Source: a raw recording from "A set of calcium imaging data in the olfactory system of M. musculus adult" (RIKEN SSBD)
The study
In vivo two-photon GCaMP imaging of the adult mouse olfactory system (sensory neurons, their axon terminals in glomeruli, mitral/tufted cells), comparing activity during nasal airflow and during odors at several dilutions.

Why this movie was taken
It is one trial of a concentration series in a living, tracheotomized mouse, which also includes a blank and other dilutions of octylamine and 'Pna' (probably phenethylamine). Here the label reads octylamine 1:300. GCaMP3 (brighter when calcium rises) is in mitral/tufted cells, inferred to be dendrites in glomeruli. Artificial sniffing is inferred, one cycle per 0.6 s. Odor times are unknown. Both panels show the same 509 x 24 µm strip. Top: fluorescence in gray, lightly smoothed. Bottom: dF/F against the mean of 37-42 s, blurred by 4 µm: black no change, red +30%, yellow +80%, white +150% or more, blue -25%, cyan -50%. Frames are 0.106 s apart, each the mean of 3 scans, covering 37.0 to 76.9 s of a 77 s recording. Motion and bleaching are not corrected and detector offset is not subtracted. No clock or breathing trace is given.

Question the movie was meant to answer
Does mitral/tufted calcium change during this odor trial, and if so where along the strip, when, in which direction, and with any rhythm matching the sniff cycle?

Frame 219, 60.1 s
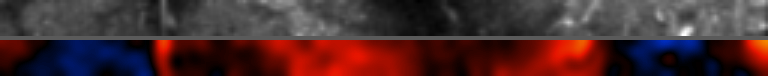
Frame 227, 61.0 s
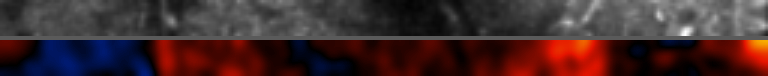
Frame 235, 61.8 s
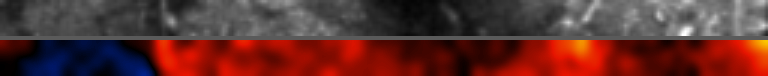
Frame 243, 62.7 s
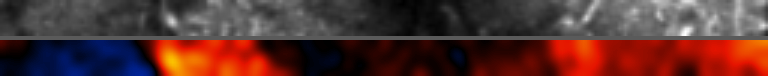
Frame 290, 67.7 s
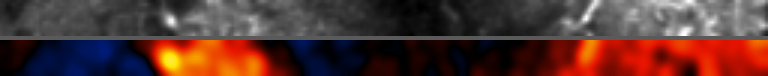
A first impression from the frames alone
Slow plateau starts during odor, steepens near probable odor offset and outlasts airflow. This compartment ignores odor onset at 55.1 s and begins a shallow climb near 59.7 s. It steepens around 62 s, when the inner part loses its odor pulses, averages about +58% at 66-67 s and still holds about +35% at the end. It hardly follows sniffs. Summed GCaMP3 decay is too short to explain this. A delayed, possibly offset-boosted persistent firing state, or release from inhibition by odor-driven neighbors, could do so. The early start means it is not a pure offset response. Notes say a similar plateau appears at octylamine 1:900 and only weakly and late in the blank.

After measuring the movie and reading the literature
One glomerulus-like region answers octylamine several seconds late
In one mouse's olfactory bulb, a small region of output dendrites stays quiet when octylamine seems to arrive, brightens slowly from about 5 to 6.5 seconds later in both octylamine trials that were opened, and stays bright after the odor seems to end, for reasons these movies cannot settle.

What these movies cannot show comes first. There is no sensory-axon imaging, no odor or airflow record, and one trial per condition in one mouse. So the cause of this response is untested.

Mitral and tufted cells carry the olfactory bulb's output, and their dendrites fill glomeruli, each fed by one receptor type. In the octylamine 1:300 trial the inner part of the middle patch brightens at about 55.2 s, when odor apparently arrives, and pulses with every 0.6 s sniff cycle. The outer part, 54 um wide, does neither: its onset step is no larger than the blank's. It begins to rise at 60.3 s, is half-way at 62.4 s, averages +90% at 65-66.5 s and is +55% at the end (the colour panel reads lower). Three-second baseline changes have SD 2%; this one is 61%. Drift is under one micrometre, the left patch does not follow, and neither smoothing, frame averaging nor black level shifts a rise of several seconds.

The delayed rise occurs in 2 of 2 octylamine trials, in the same pixels, and in 0 of 3 other trials apart from a small creep in Pna 1:100. At 1:900 it is later: onset 61.2-61.8 s, midpoint 64.7 s. Two trials do not make a concentration rule. Nor is the region unique: right and edge regions also rise late at 1:300.

Two parts of the first reading fall. The steep phase does not track odor offset: the falls that mark offset are at 61.3-62.6 s, but the steepest point moves from 62.25 s to 66.2 s between the octylamine trials. And the neighbors' falling silent is not enough: in Pna 1:2700 they stop abruptly at 61.3-61.8 s while the outer region stays flat until 70 s.

A second change comes at about 70 s, when the sniff rhythm stops. The outer region ends higher in 4 of 5 movies, but not in this one (-1 point), where it rises only briefly. Two other regions rise in all five. This may be release from airflow-driven inhibition; it is not specific to the outer part.

The best account is a slow, long-lasting mitral/tufted response to octylamine. Lingering odor is an equal rival, because the inner region stays above the blank, with larger sniff pulses, until 70 s. Slow-rising mitral responses are already published (PMC4219419), as is lasting post-odor glomerular activity (PMC13066794). The likely source paper was not openly available. What is left as new is one more example, under artificial sniffing.

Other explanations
1. Lingering or slowly accumulating octylamine driving a slow or high-threshold input. For: inner region stays above blank; earlier at the higher concentration; right and edge also rise late at 1:300. Against: little sniff rhythm in the outer region; signal persists after the rhythm stops, though odor may stay in still air. Likelihood 0.45.

2. Release from inhibition by odor-driven neighbors. For: right region is suppressed early at 1:300. Against: in Pna 1:2700 inner and right regions fire strongly and stop at 61.3-61.8 s, but the outer region stays at 0 until 70 s; right rises together with outer at 1:300. Neighbors outside the strip are untested. Likelihood 0.1.

3. Pure odor-offset response. Against: onset 60.3 s at 1:300 precedes the offset falls (61.3-62.6 s). At 1:900 the onset (61.2-61.8 s) falls at or just before them, so that trial alone cannot exclude it. Likelihood 0.1.

4. Spontaneous slow burst or change of state. Against: 2 of 2 octylamine trials, absent in blank. For: file numbers 14 and 15 are neighbors and nothing is repeated. Likelihood 0.1.

5. Motion, focus, bleaching: 0.03.

Separate event, rise when the rhythm stops: release from airflow-driven inhibition is possible, but the left patch (+4 to +23 points) and x 470-540 (+19 to +32) also rise in all 5 movies, so it is not special to this region.

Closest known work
Nearest: PMC4219419 (opened passages): anesthetized mice, GCaMP3, 15-s odors. Mitral cells and glomerular interneurons show slow rise and slow decay, some increase throughout, only about 25% peak within 3 s; mitral cells occasionally show off-responses; tufted cells mostly adapt fast. Same: delayed, slow M/T response. Different: cell bodies, not glomerular dendrites under artificial sniffing. Left as new: only this example, with onset about 1 s earlier at 1:300 than at 1:900 in one trial each, and what happens when the sniff rhythm stops.

PMC13066794 (opened passages): awake mouse M/T glomerular dendrites; OFF responses anticorrelated with ON, odor decodable 10-50 s after offset. Different: awake, starts after odor end.

PMC3610170 (opened passages): M/T glomerular imaging; apparent offset responses can come from sniff bursts in awake mice. Different: sniffing here is artificial.

Abstract only: PMC4254087 (rat mitral cells with spontaneous bursts over 100 s), PMC3578271 (juxtaglomerular offset responses), PMC6397952 (M/T coding of concentration change).

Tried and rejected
Rejected: motion, repeated frames, saturation, display scaling; offset-locked steepening; simple release from imaged neighbors; one steady plateau.
Results against my own reading: the net rise after the rhythm stops fails in the main movie (-1 point); left and x 470-540 show it in all 5 movies; its fitted start at 1:300 is 69.4 s, before the last inner sniff peak (69.7-69.9 s), and the blank's fitted break was a small fall, so "triggered by airflow stop" is not secure; right and edge regions also rise late; Pna 1:100 creeps before 70 s; the 1:900 onset moves by 0.6 s with fit window (61.2-61.8 s); the bootstrap is within one trial and takes no account of trial-to-trial variation. One search was refused because the limit was reached.

